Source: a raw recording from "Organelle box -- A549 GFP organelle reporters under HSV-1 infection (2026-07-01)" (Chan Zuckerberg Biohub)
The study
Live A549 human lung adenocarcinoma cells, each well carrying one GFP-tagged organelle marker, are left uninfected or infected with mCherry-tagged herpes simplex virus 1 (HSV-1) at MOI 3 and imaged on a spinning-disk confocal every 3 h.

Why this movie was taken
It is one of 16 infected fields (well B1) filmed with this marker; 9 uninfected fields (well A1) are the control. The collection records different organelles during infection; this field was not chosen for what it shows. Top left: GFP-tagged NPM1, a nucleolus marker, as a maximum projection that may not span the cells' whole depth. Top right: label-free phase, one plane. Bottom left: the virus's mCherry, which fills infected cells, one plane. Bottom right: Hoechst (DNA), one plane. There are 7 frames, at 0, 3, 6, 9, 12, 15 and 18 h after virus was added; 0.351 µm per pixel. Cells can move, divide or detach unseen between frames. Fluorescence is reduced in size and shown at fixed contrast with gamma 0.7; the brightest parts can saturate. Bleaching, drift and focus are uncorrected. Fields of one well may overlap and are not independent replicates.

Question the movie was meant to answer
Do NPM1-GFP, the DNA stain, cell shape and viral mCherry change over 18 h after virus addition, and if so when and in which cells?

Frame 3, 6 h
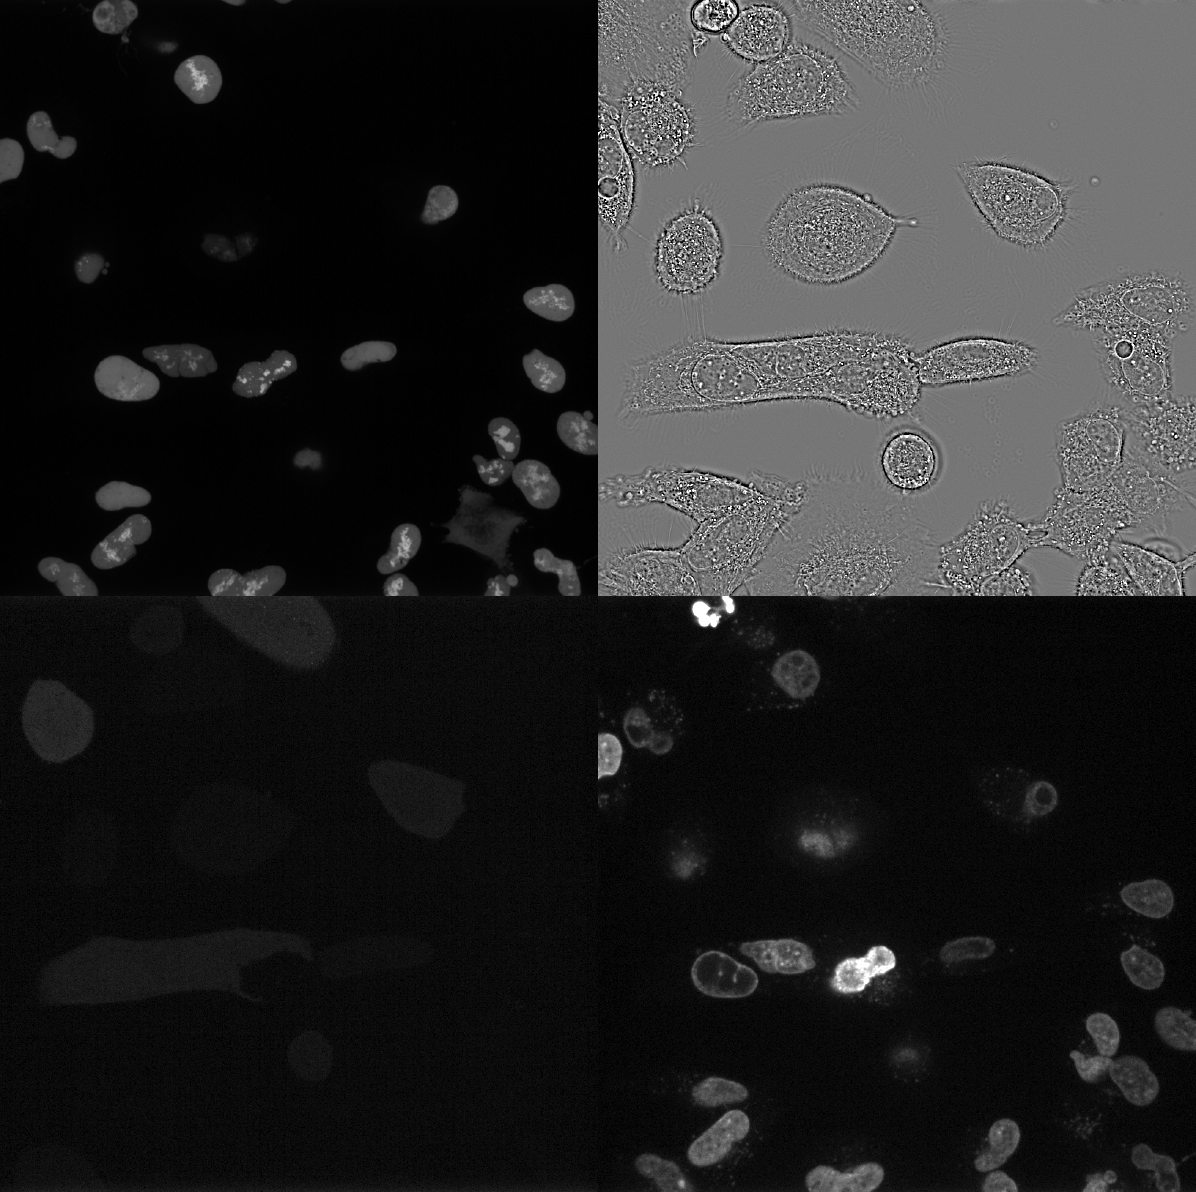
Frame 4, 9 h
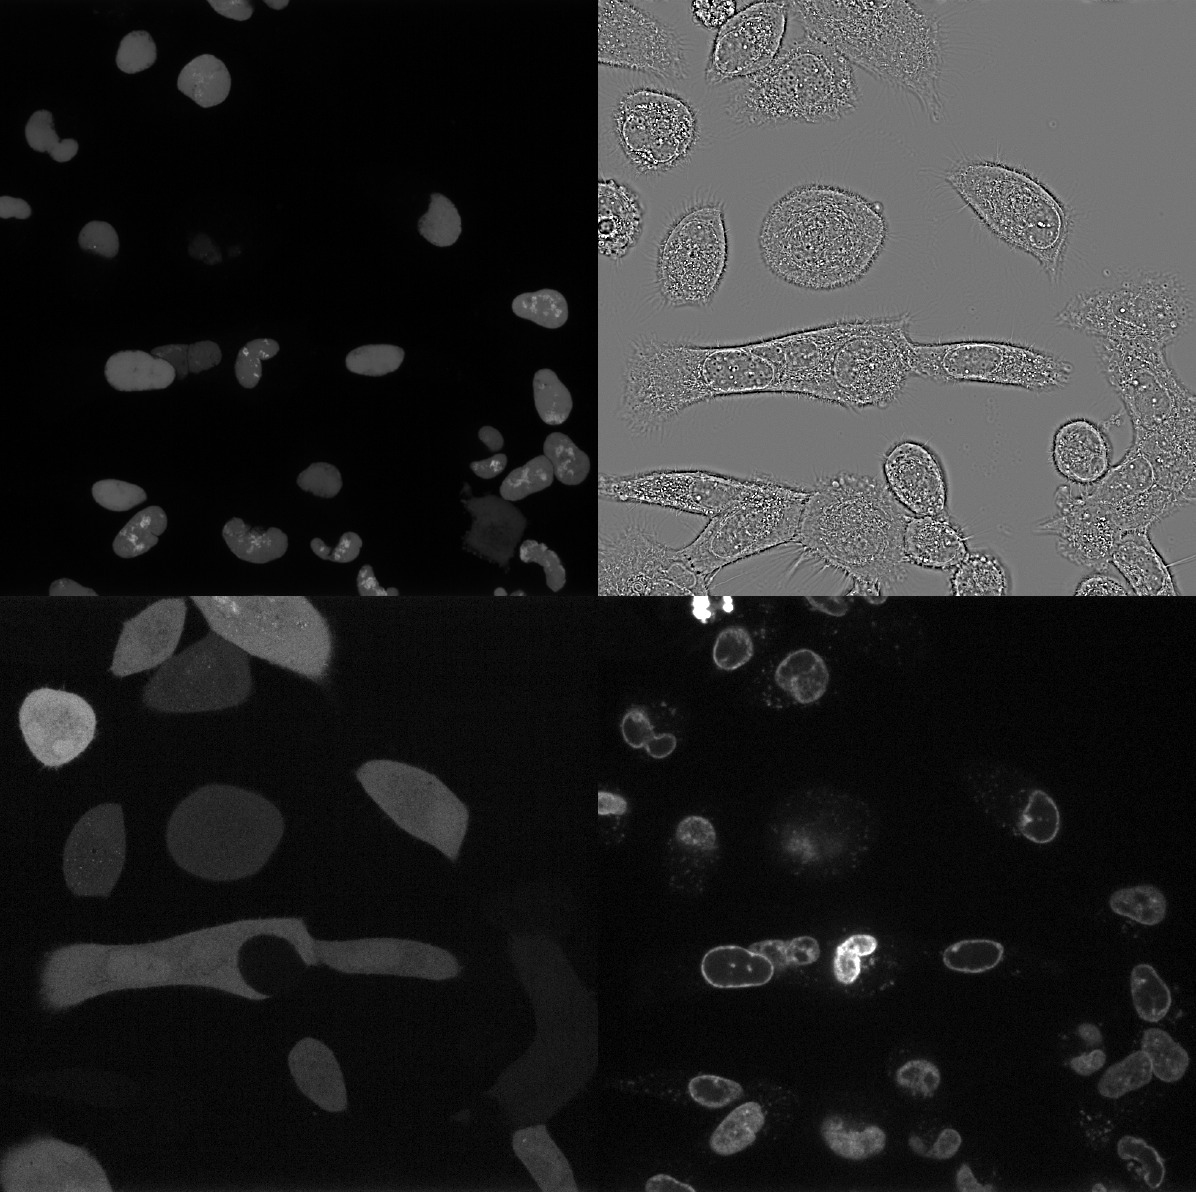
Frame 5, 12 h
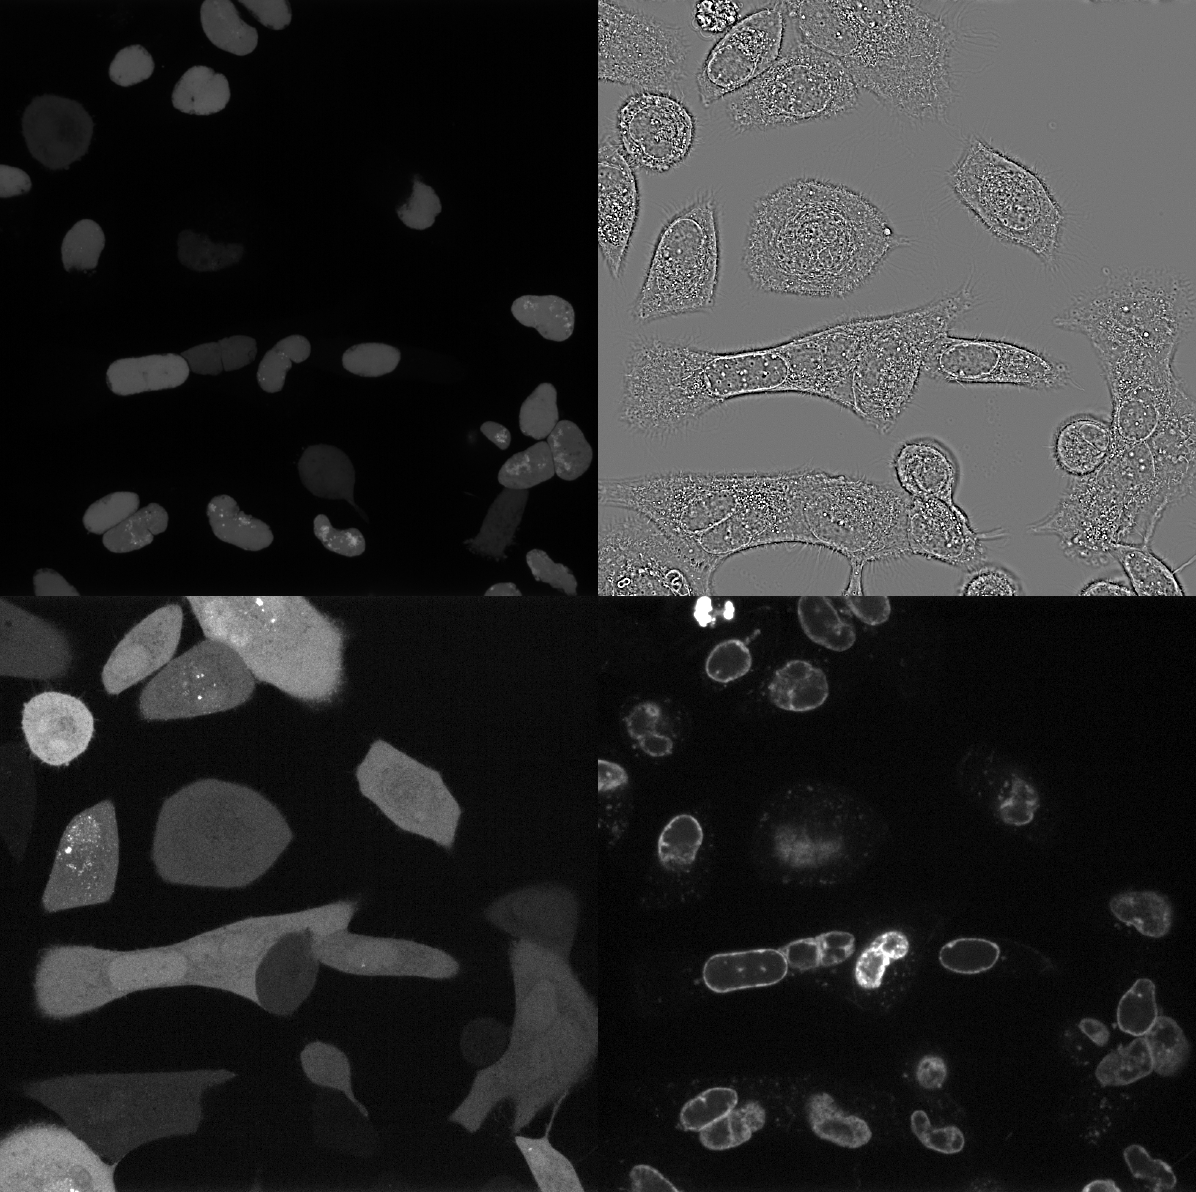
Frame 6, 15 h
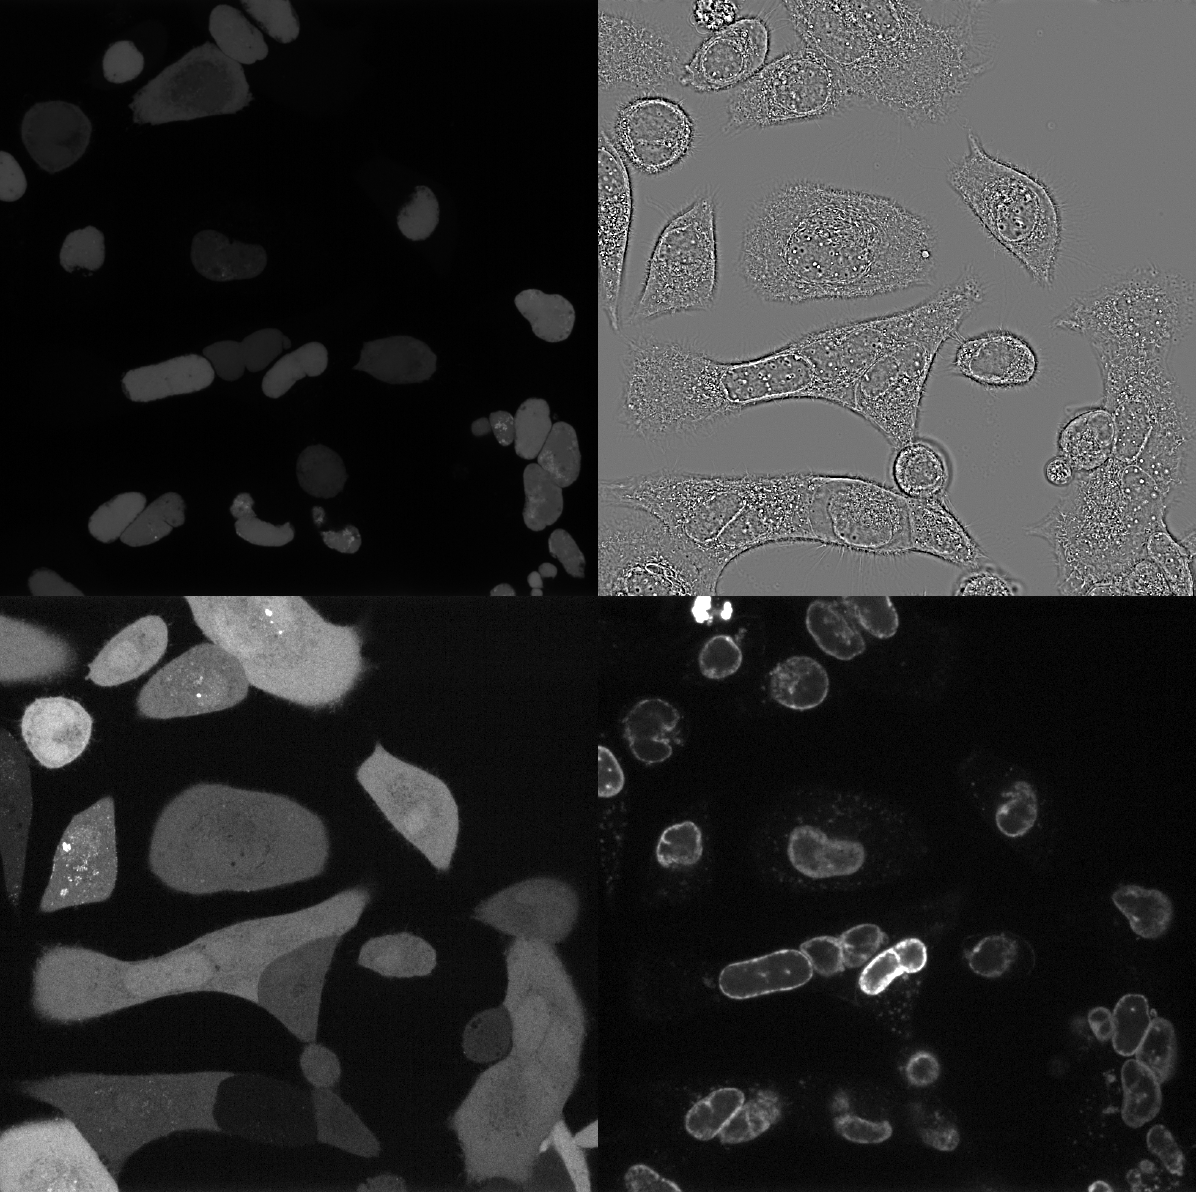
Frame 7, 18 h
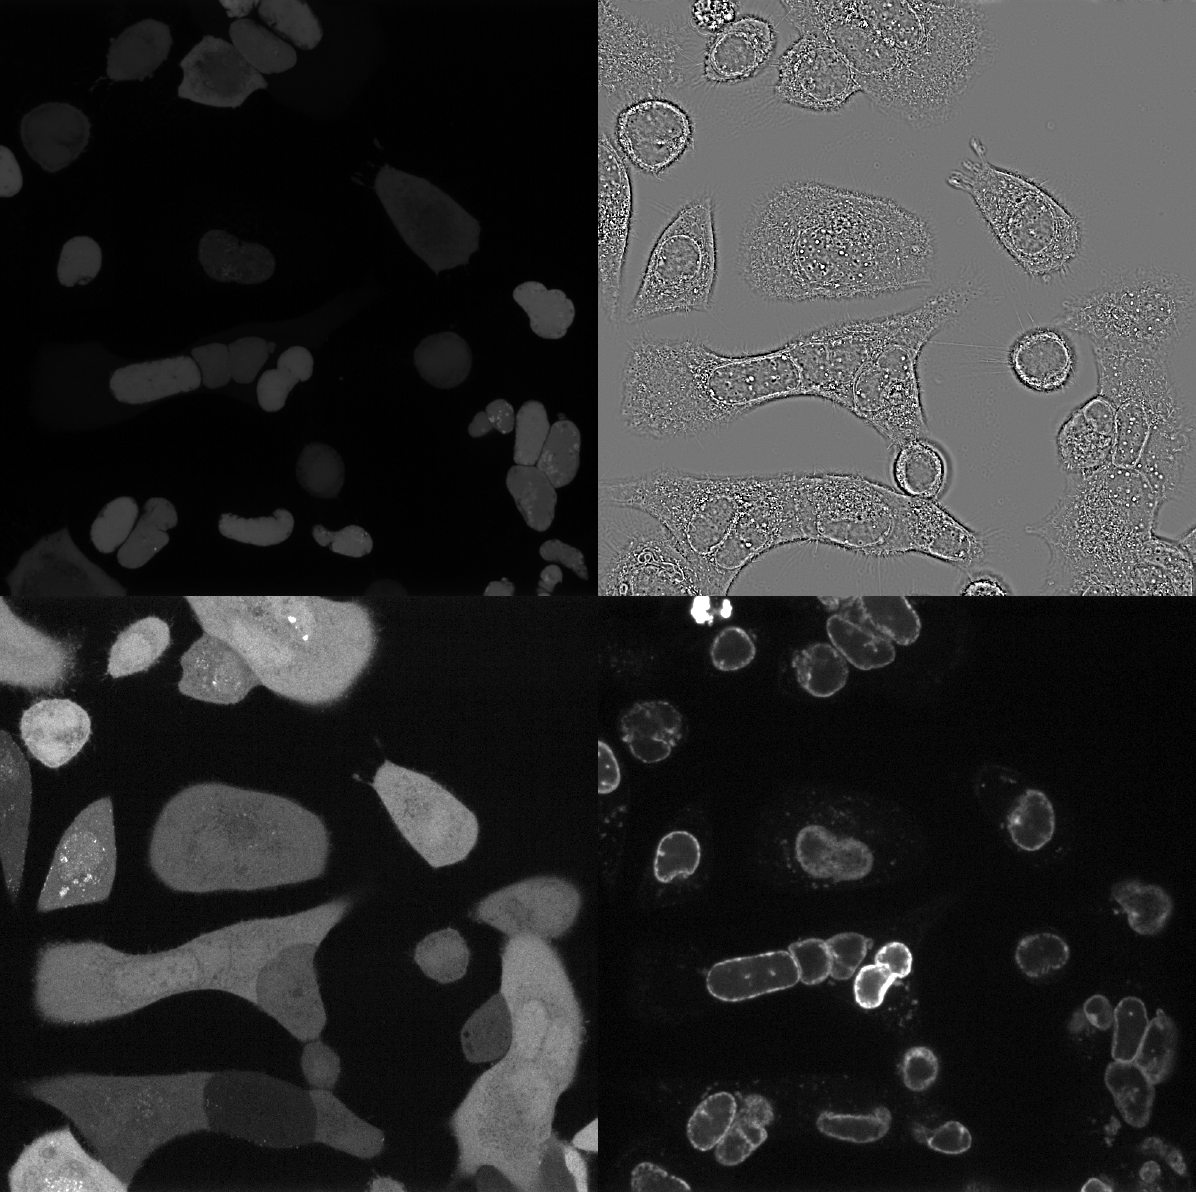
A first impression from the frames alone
NPM1-GFP escapes into the cytoplasm while the Hoechst rim persists. In a subset of cells nuclear NPM1-GFP falls to about the dim cytoplasmic level within one 3 h interval, sometimes after a faint cytoplasmic rise one frame earlier, while several nuclei keep a Hoechst rim and mCherry stays in the cell. The large top cell is equally bright in mCherry but still holds most NPM1 in its nuclei, so reporter level does not set the time. Chromatin at the rim with loss of a soluble nuclear protein suggests selective leakiness, pore damage or altered transport rather than lysis.

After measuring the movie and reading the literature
Infected nuclei abruptly spill NPM1 into the cytoplasm
From about 12 hours after herpes virus was added, a minority of infected lung cells abruptly lose a nuclear protein (NPM1-GFP) from the nucleus into the rest of the cell, while the DNA-stained nucleus and the red viral reporter usually stay in place; why it happens is untested.

In healthy cells NPM1 sits in nucleoli and nucleoplasm. Here HSV-1 first disperses it through the nucleus, a redistribution already linked to viral UL24 (PMC3019417). From 12 h some cells do something further: nuclear GFP is suddenly everywhere in the cell.

The tests that would name the cause could not be run: no envelope marker, inert probe, export block or death marker was imaged, and frames are 3 h apart.

What is seen holds for 7 of 7 named cells, one of them edge-cut. In the six measurable nuclei GFP falls about 2.6- to 3.9-fold in one interval, and in cells with a clean mask the nucleus/cytoplasm ratio drops from tens or more to 0.7-1.4. GFP is roughly conserved in the five cells that could be summed, so it has moved rather than vanished. By eye 24 cells do this in four infected fields of one well, and 16 of 18 interior ones keep a Hoechst outline. Automatic counts, which miss some, give 2/62, 7/79 and 11/74 nuclei at 12, 15 and 18 h, with no significant mCherry difference. In two uninfected fields the pattern appears only around division: 9 of 474 measurements. The GFP is a maximum projection, which can distort ratios and sums, but formerly bright nuclei going dim beside bright neighbours is not produced by it.

I favour failure of the nuclear retention barrier (about 55%). One B_1_9 cell supports a local event: three nuclei, all bright at 15 h, read 42, 94 and 176 at 18 h beside cytoplasm of 62, with equal mCherry. But this is 1 of 3 released cells with several nuclear bodies: in the main upper-left cell both lobes fell together, and the third is unassignable. Also against simple leakage, several nuclei settle below the cytoplasm (49/81 for 3 h), so binding or export may contribute. Cell death is a serious rival (25%): 6 of 11 measurable released cells shrink by at least a quarter around or after release, against 1 of 5 unreleased, although some release without shrinking. The first reader's 'selective' leakiness is untested, since one protein was followed; a faint early rise was clear in only 2 of 4 cells.

No paper accompanies the record. HSV-1 pore dilation and envelope impairment are known from electron microscopy (PMC6584977). What remains new is the live timing: abrupt, asynchronous NPM1 escape in a minority of infected cells. Unequal loss between nuclei of one cell is a lead to be tested with an inert probe, a lamina marker and a death reporter.

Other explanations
1. Barrier opening as part of cell death: about 25%, overlapping with the above. For: of 11 released cells with a usable footprint, 6 shrink by 25% or more around or after release (for example 5751 to 2354, 6332 to 2932 px), against 1 of 5 usable unreleased cells; the centre-right and top values may include a neighbour. Against: 5 of 11 do not shrink that much (upper-right 6531 to 6293), although two of these have no later frame; cells keep mCherry and GFP.
2. Regulated export or failed import of NPM1: about 15%. For: nuclei below cytoplasm in several cells. Against: unequal nuclei in one cell; but nuclei may differ in pores or binding.
3. Mitosis: 1%. Same GFP pattern in controls but condensed chromatin; released infected nuclei are rimmed.
4. Artefact: 2%. Neighbours in the same frame stay bright; late GFP is unsaturated; unreleased cells with mCherry above 300 have GFP cytoplasm of 1-5. The maximum projection could hide a nucleus below bright cytoplasm and distort N/C and sums, but cannot make a formerly bright nucleus read dim unless it left the stack, and Hoechst outlines remain.
5. Degradation with new cytoplasmic synthesis: 2%; GFP is roughly conserved.

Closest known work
Nearest: PMC6584977 (opened; Wild 2019): HSV-1 in Vero cells; dilated pores growing into impaired envelope areas, nuclear matter protruding; cites HSV-1 envelope breakdown (Maric 2014, not opened). Same: HSV-1 weakens the envelope. Differs: fixed ultrastructure; parts read show no live release of a nuclear protein or its timing.
PMC3019417 (opened; meeting abstract): UL24 redistributes B23/NPM1 in HSV-1. Same: NPM1 leaves nucleoli. Differs: no abrupt later escape to the cytoplasm.
PMC10535440 (opened at passages): UL24 shuttling; cites B23 redistribution; no escape in passages read.
PMC8146395 (opened at passages): review listing envelope breakdown and defective pores as other exit routes.
PMC5378911 (opened at passages): gaps in marginalised chromatin; leakage not addressed in passages read.
Left as new: live, cell-by-cell timing of NPM1 escape.

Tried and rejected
Rejected: mitosis, bleaching/focus/saturation, bleed-through. Narrowed: 'nucleus by nucleus' to one cell, 'no shrinkage' to 5 of 11. Not used: N/C where the Hoechst mask swallowed a rounded cell or merged neighbours, merged or frame-cut footprints, a cytoplasm disk off the cell (B_1_2 (165,138) at 18 h) and another partly off (small differences in hand disks). A few control cells with cytoplasmic GFP plus a bright nucleus look recently divided or overlapping but were not tracked. Four listed uninfected fields were not opened.

